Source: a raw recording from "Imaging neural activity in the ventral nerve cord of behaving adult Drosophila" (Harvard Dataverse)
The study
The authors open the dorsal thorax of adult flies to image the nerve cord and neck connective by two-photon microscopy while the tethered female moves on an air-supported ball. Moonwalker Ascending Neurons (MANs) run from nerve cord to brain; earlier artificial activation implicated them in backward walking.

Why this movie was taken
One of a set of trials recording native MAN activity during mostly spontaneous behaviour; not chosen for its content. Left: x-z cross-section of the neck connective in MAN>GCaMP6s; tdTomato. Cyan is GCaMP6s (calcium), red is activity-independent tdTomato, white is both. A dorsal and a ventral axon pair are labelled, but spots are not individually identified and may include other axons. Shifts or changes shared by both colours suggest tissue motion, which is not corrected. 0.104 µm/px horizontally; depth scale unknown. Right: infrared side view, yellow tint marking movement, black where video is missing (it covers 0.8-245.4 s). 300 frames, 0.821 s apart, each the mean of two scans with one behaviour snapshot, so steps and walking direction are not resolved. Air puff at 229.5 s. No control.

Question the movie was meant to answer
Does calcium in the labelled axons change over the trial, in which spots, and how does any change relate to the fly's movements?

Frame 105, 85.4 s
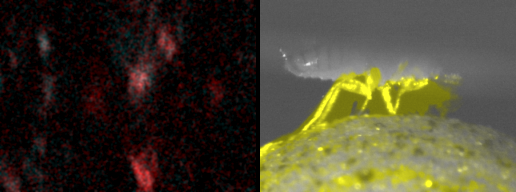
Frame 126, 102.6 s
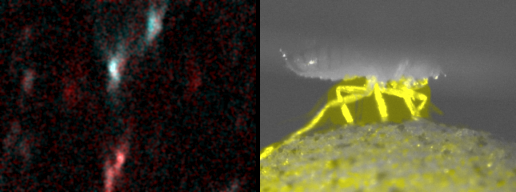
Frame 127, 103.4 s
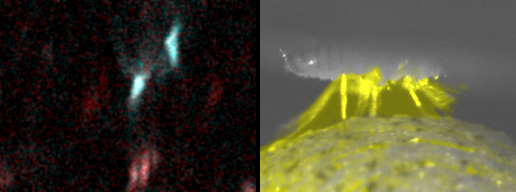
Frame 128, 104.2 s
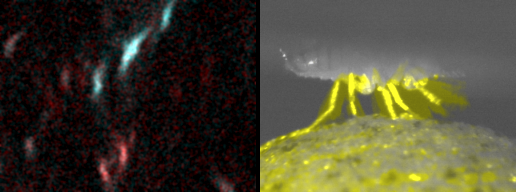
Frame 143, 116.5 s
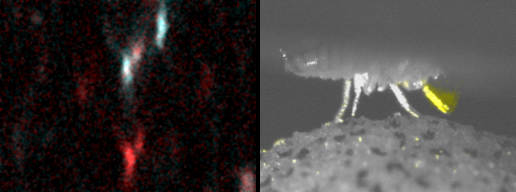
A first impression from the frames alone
Calcium bursts often begin while the legs are sharply flexed or bunched under the body. Seen in frames: at or within a sample or two of several dorsal rises, the legs leave their usual spread pose. They are bunched at 76.3 s, folded under the body at 102.6 and 119.0 s, gathered at 140.3 s, bent at 153.5 s and drawn in under the head after the puff at 230.6 s. Most sheet samples from the low-calcium running stretches (54-70 s, 183-229 s) show more extended, spread legs. Inference: the trigger could be a discrete whole-leg act, such as bracing, pushing the ball or starting a reversal, instead of speed or movement onset as such. Posture would be a more specific correlate than the ball lulls already noted. One snapshot per 0.8 s and selection after the fact limit confidence.

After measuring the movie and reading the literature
Calcium bursts often begin with folded legs
In this walking fly, about half of the calcium bursts in a pair of nerve fibres began within a frame of the legs looking sharply bent or gathered, probably snapshots of the ball-pushing act that the original authors already linked to these cells.

Moonwalker ascending neurons run from the fly's nerve cord to its brain. The first reader noticed that calcium bursts in the brighter, probably dorsal, pair often start when the legs look folded, and suggested a discrete leg act as the trigger. First, what could not be tested: steps, direction and force are not visible at one snapshot per 0.8 s, and ball rotation was not measured, so the act, its order and its cause remain inference.

The correlation holds in this movie. 8 of 15 bursts had a sharply flexed frame within one frame, against 2.3 expected. None of 94 low-calcium running frames was strictly flexed, the reader's own refutation test. Looser scoring finds three without bursts. The ratio rose by 0.51 across 16 flexed frames, beyond every circular shift. Red signal and the ventral pair barely changed, so tissue motion, optical sectioning or averaging two scans is unlikely to produce it. Contrast is fixed and no frames repeat; the snapshots undersample posture, so coverage is a lower bound.

I had seen the onset frames before scoring. Without frames seen earlier, the main effect is +0.20 and not significant (p=0.11), while the second trial of the same fly keeps +0.12 (p=0.035). I therefore trained a posture detector on that second trial, without calcium, and applied it here. It scored high at bursts (p=0.0035) and predicted rises.

Repetition is mixed. In the second trial, 4 of 17 bursts against 0 of 27 controls were strongly flexed, but coverage within one frame was 7 of 17 (p=0.09). In fly 4, strict visual scoring showed nothing. The detector predicted rises in one trial (p=0.0036), not clearly in the other. I claim the link clearly for one fly, suggestively for two.

What is the act? The ball sat below its median height in 13 of 16 and 23 of 27 flexed frames, and lower just before the steepest rise in both trials, but not in fly 4. This suggests a push or brace. The source paper reports that dorsal MAN events accompany fore-aft ball rotations when flies extend all six legs to push down, and a later study found MANs encode pushing and backward walking. So the proposed trigger was already reported.

What is left is small: legs look bent here, whereas the paper says extended. Low-ball frames without bent legs carried no rise, which speaks against ball lowering alone. Bent and extended may be two phases of one push. Full-rate joint tracking would settle it.

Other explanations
1. Slowing, stopping or restarting, with posture incidental (0.12). For: main ball sharper at the onset frame (+0.83 SD, p=0.002). Against: not in the other 3 movies; in slow moving/slow frames a rise follows 3/3 flexed vs 23% of 62 (main) and 4/5 vs 31% of 26 (fly3_1438), small counts; the flexed term survives regression on ball height, sharpness and prior ratio (p=0.0036 in both).
2. Backward stepping or reversal (0.1, may overlap with pushing). For: MANs encode backward walking too. Direction is not resolved, so untested.
3. Leg flexion itself is encoded (0.1). For: flexion outperforms ball height in the regression. Against: 7 of 15 main events lack it; mixed in fly 4.
4. Selection or rater bias (0.05). For: effect weakens to p=0.11 in main without previously seen frames. Against: a detector trained on the other trial, without calcium, gives p=0.0035 at main events.
5. Tissue motion, projection or averaging (0.02). Against: red flat, ventral unchanged.

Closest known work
PMC6197219 (opened, passages read): nearest; same data, cells and probably the same act; describes leg extension and ball rotation, not bent legs. PMC10076225 (opened, passages read): MANs encode pushing and backward walking, forward walking more weakly; joint-angle encoding weak across ascending neurons. PMC11446846 (opened, passages read): different ascending neurons (BRK, 'brake') active in ball-pushing and grooming. PMC7710706 (not opened, search entry only): MDN targets in backward walking. Left as new: only the bent-leg, ball-lowered snapshot as a correlate, in one fly clearly.

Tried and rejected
Single automatic leg-spread measures at calcium events: no consistent effect. My first draft called them too coarse to detect folding; a check shows some do separate flexed frames, so that excuse is withdrawn, and a combined detector was built. Trained on main, the detector is weaker: fly3_1438 rises p=0.0036 but event frames p=0.31; fly4_1633 moving frames reversed. Ball sharpness: main only. Ball height alone: no rise without flexion. Fly 4 strict visual scoring: no enrichment. Ball-edge column bands agreed weakly (r 0.18-0.36), though the two height measures correlated at 0.78 and 0.66.

